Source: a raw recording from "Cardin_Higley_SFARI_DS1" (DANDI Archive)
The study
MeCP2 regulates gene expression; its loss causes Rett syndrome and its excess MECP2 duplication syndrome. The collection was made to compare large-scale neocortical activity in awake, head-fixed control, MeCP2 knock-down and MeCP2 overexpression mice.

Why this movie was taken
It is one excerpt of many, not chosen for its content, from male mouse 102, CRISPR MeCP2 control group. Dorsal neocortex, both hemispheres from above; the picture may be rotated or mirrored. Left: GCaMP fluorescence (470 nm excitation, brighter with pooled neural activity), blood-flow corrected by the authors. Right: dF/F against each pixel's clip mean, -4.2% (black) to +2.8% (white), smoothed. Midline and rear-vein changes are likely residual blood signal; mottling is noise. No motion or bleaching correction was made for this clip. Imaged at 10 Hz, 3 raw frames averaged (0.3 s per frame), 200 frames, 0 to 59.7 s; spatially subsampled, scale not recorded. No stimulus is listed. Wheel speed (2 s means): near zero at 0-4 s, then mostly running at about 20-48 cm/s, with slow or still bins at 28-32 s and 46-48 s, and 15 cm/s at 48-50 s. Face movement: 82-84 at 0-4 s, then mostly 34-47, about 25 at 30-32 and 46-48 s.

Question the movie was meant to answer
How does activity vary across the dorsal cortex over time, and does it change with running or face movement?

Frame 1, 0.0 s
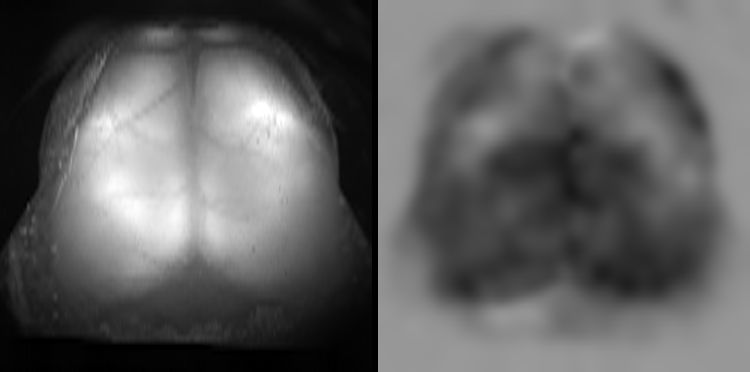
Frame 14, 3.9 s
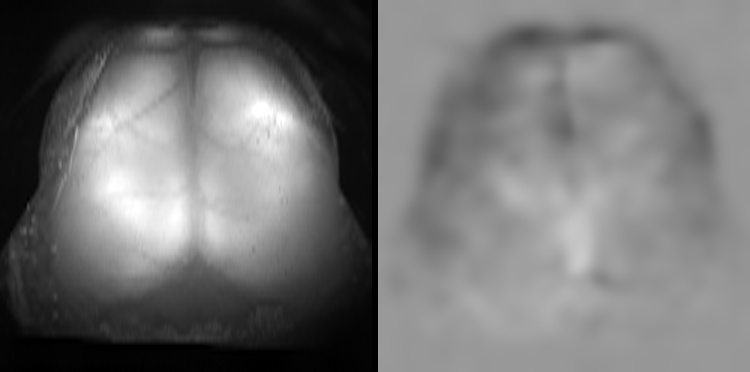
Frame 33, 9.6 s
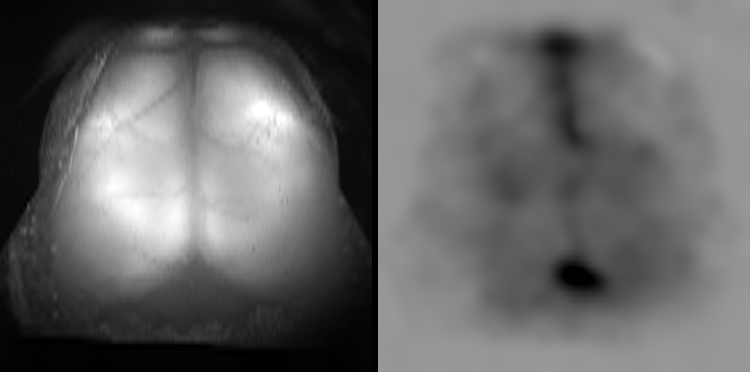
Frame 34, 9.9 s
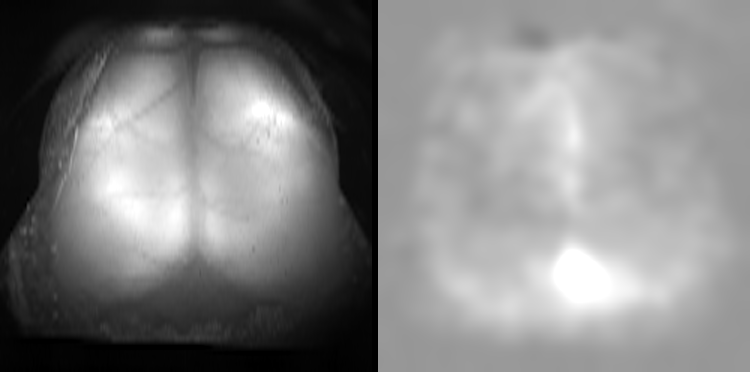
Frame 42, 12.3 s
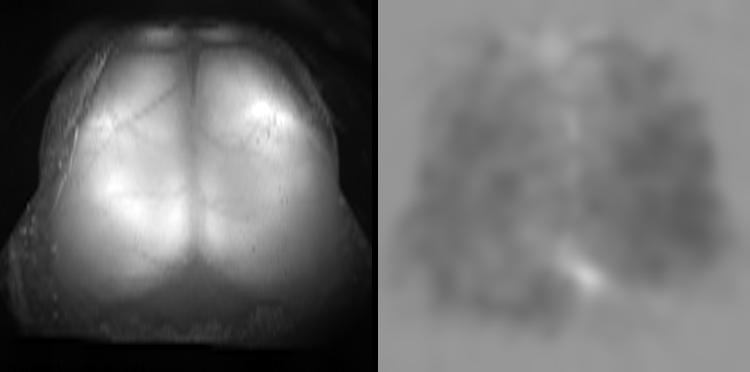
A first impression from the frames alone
Cortex is low while the confluence is near average, separating the still-state low from that vein. Seen: at 0.0 s posterior and medial cortex is deeply low while the confluence is not dark. At 3.3 s cortex is about 1.8% low while the confluence is only weakly dark and the rear sinus is slightly brighter than the tissue. In later pauses the confluence is at the dark end of the scale. Inference: these frames argue for a neural part of the still-state low, which the correlation of the veins with running otherwise obscures. The anterior sinus is still dark, so blood is not excluded.

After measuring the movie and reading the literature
Cortex dim, veins only mildly dark, while still
In the first four seconds, with the wheel nearly still but the face moving strongly, the mouse's cortex was about as dim as in later quiet pauses while the large veins were much less dark; the gap is real in this one pause of three, but whether nerve activity or blood caused it is untested.

What cannot be tested comes first. The reflectance match named by the first reader cannot be run, nor can vein history before the clip, face video or another high-face still bout. So cause is open.

In this control mouse the large dorsal veins brighten with running and darken at rest (bin correlations 0.68-0.85). The opening pause breaks the pattern, though not as worded: the confluence averages about -2.5% and touches the display floor. Relative to later pauses it is mild. Unclipped, it is -3.1% against -10.9% and -7.5%, and the left rear sinus -0.4% against -5.0% and -2.7%, while medial-posterior cortex is similarly low, -1.9 against -2.4 and -1.6%.

Predicting cortex from four veins on running frames, the opening is 1.3% too low and the later pauses fit: 1 of 3 pauses. All 15 vein subsets keep the opening below every running bin, but with single veins later pauses also go low, and pause 2 is partly extrapolated. Anterolateral cortex stays within running limits, so the claim narrows to medial and posterior cortex.

Elsewhere the evidence is mixed, and corrects my first reading. Vein-matched excess lows appear in 13 of 53 still bins in 3 of 5 other movies, including one of -1.62% in a quiet-face pause, and in none of 5 still bins in the other two. Two positive movies have few running bins. A sliding-window form found nothing as extreme. High face movement (82-84 here) is thus not required, and no universal still-state low is shown.

Large veins do not report tissue blood: draining and meningeal veins lose haemoglobin as cortical vessels gain it (PMC11931294), dural vessels mostly constrict while pial dilate, veins change over tens of seconds, and GFP alone changes with locomotion. A mismatch can therefore be blood. Bilateral medial patches in the opening and on stopping in another movie favour some neural part, by shape only. I put blood at about 45% and neural calcium at about 35%.

Processing: averaging three frames and smoothing over 5 raw pixels blend veins with tissue; the clip mean shifts all pauses equally and cannot make their differences; excerpting hides earlier behaviour and could matter; upstream blood correction could create the mismatch. Rigid motion and clipping do not explain it. Nothing in the record reports this and no paper from the dataset was found.

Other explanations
(1) A general neural still-state low, as proposed. For: 15 of 57 still bins over six movies (2 of 4 here, 13 of 53 elsewhere) lie below every running bin after vein matching; bilateral medial patches. Against: 42 of 57 do not; two movies show none, including the same-id one; residuals cannot separate neural from tissue blood. About 20%.
(2) Tissue blood volume or oxygenation left after correction, independent of large veins. For: published vein-cortex dissociation, GFP alone changing with locomotion. Against: not measured here; signal already corrected by the authors. About 45% as main cause.
(3) Reduced posterior/medial neural calcium in this bout only. For: patterned low, anterolateral patches bright. Against: patches do not identify the broad low's cause. About 15% (with (1), 35% neural).
(4) Vein history: the clip opens mid-pause and veins are slow. Short lags leave -1.11; longer history is untestable. About 20%, overlapping (2).
(5) Rigid motion, clipping, display: under 5%. Axial motion not excluded.

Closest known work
Nearest: PMC11931294 (opened, passages): locomotion lowers haemoglobin early in draining and meningeal veins, then raises it in whisker-cortex vessels. Same: large veins and cortex dissociate. Differs: reflectance, locomotion onset, no calcium. Left as new: one pause in which calcium-channel cortex is low while large veins are only mildly dark.
PMC4181491 (opened, full abstract): most dural vessels constrict and all pial vessels dilate in locomotion; two-photon diameters.
PMC12119086 (opened, passages): activity-independent GFP changes with locomotion, including widefield; authors suspect sagittal sinus and local vessels are less well correlated.
PMC8802326 (opened, passages): fidgeting drives neural and blood signals, veins dilate over tens of seconds, grooming without net ball motion.
PMC4922613 (opened, passages): global haemodynamic fluctuations tied to pupil; vessels and nearby pixels weigh differently.

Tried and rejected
Confluence 'near average': rejected. My own first conclusion, that the excess low is confined to the opening and absent elsewhere: withdrawn after the bin test of a check (13 of 53 other still bins, 3 of 5 movies). Whole-cortex extent: rejected, anterolateral residual is within running limits. Rigid motion: rejected with planted 0.5 px control (the attempt in a check failed on a library argument). Vein clipping: checked on the left panel. Short vein lags: effect remains. Single-vein matching: later pauses also go low. Not runnable: reflectance match, longer vein history, face video, other high-face still bouts.

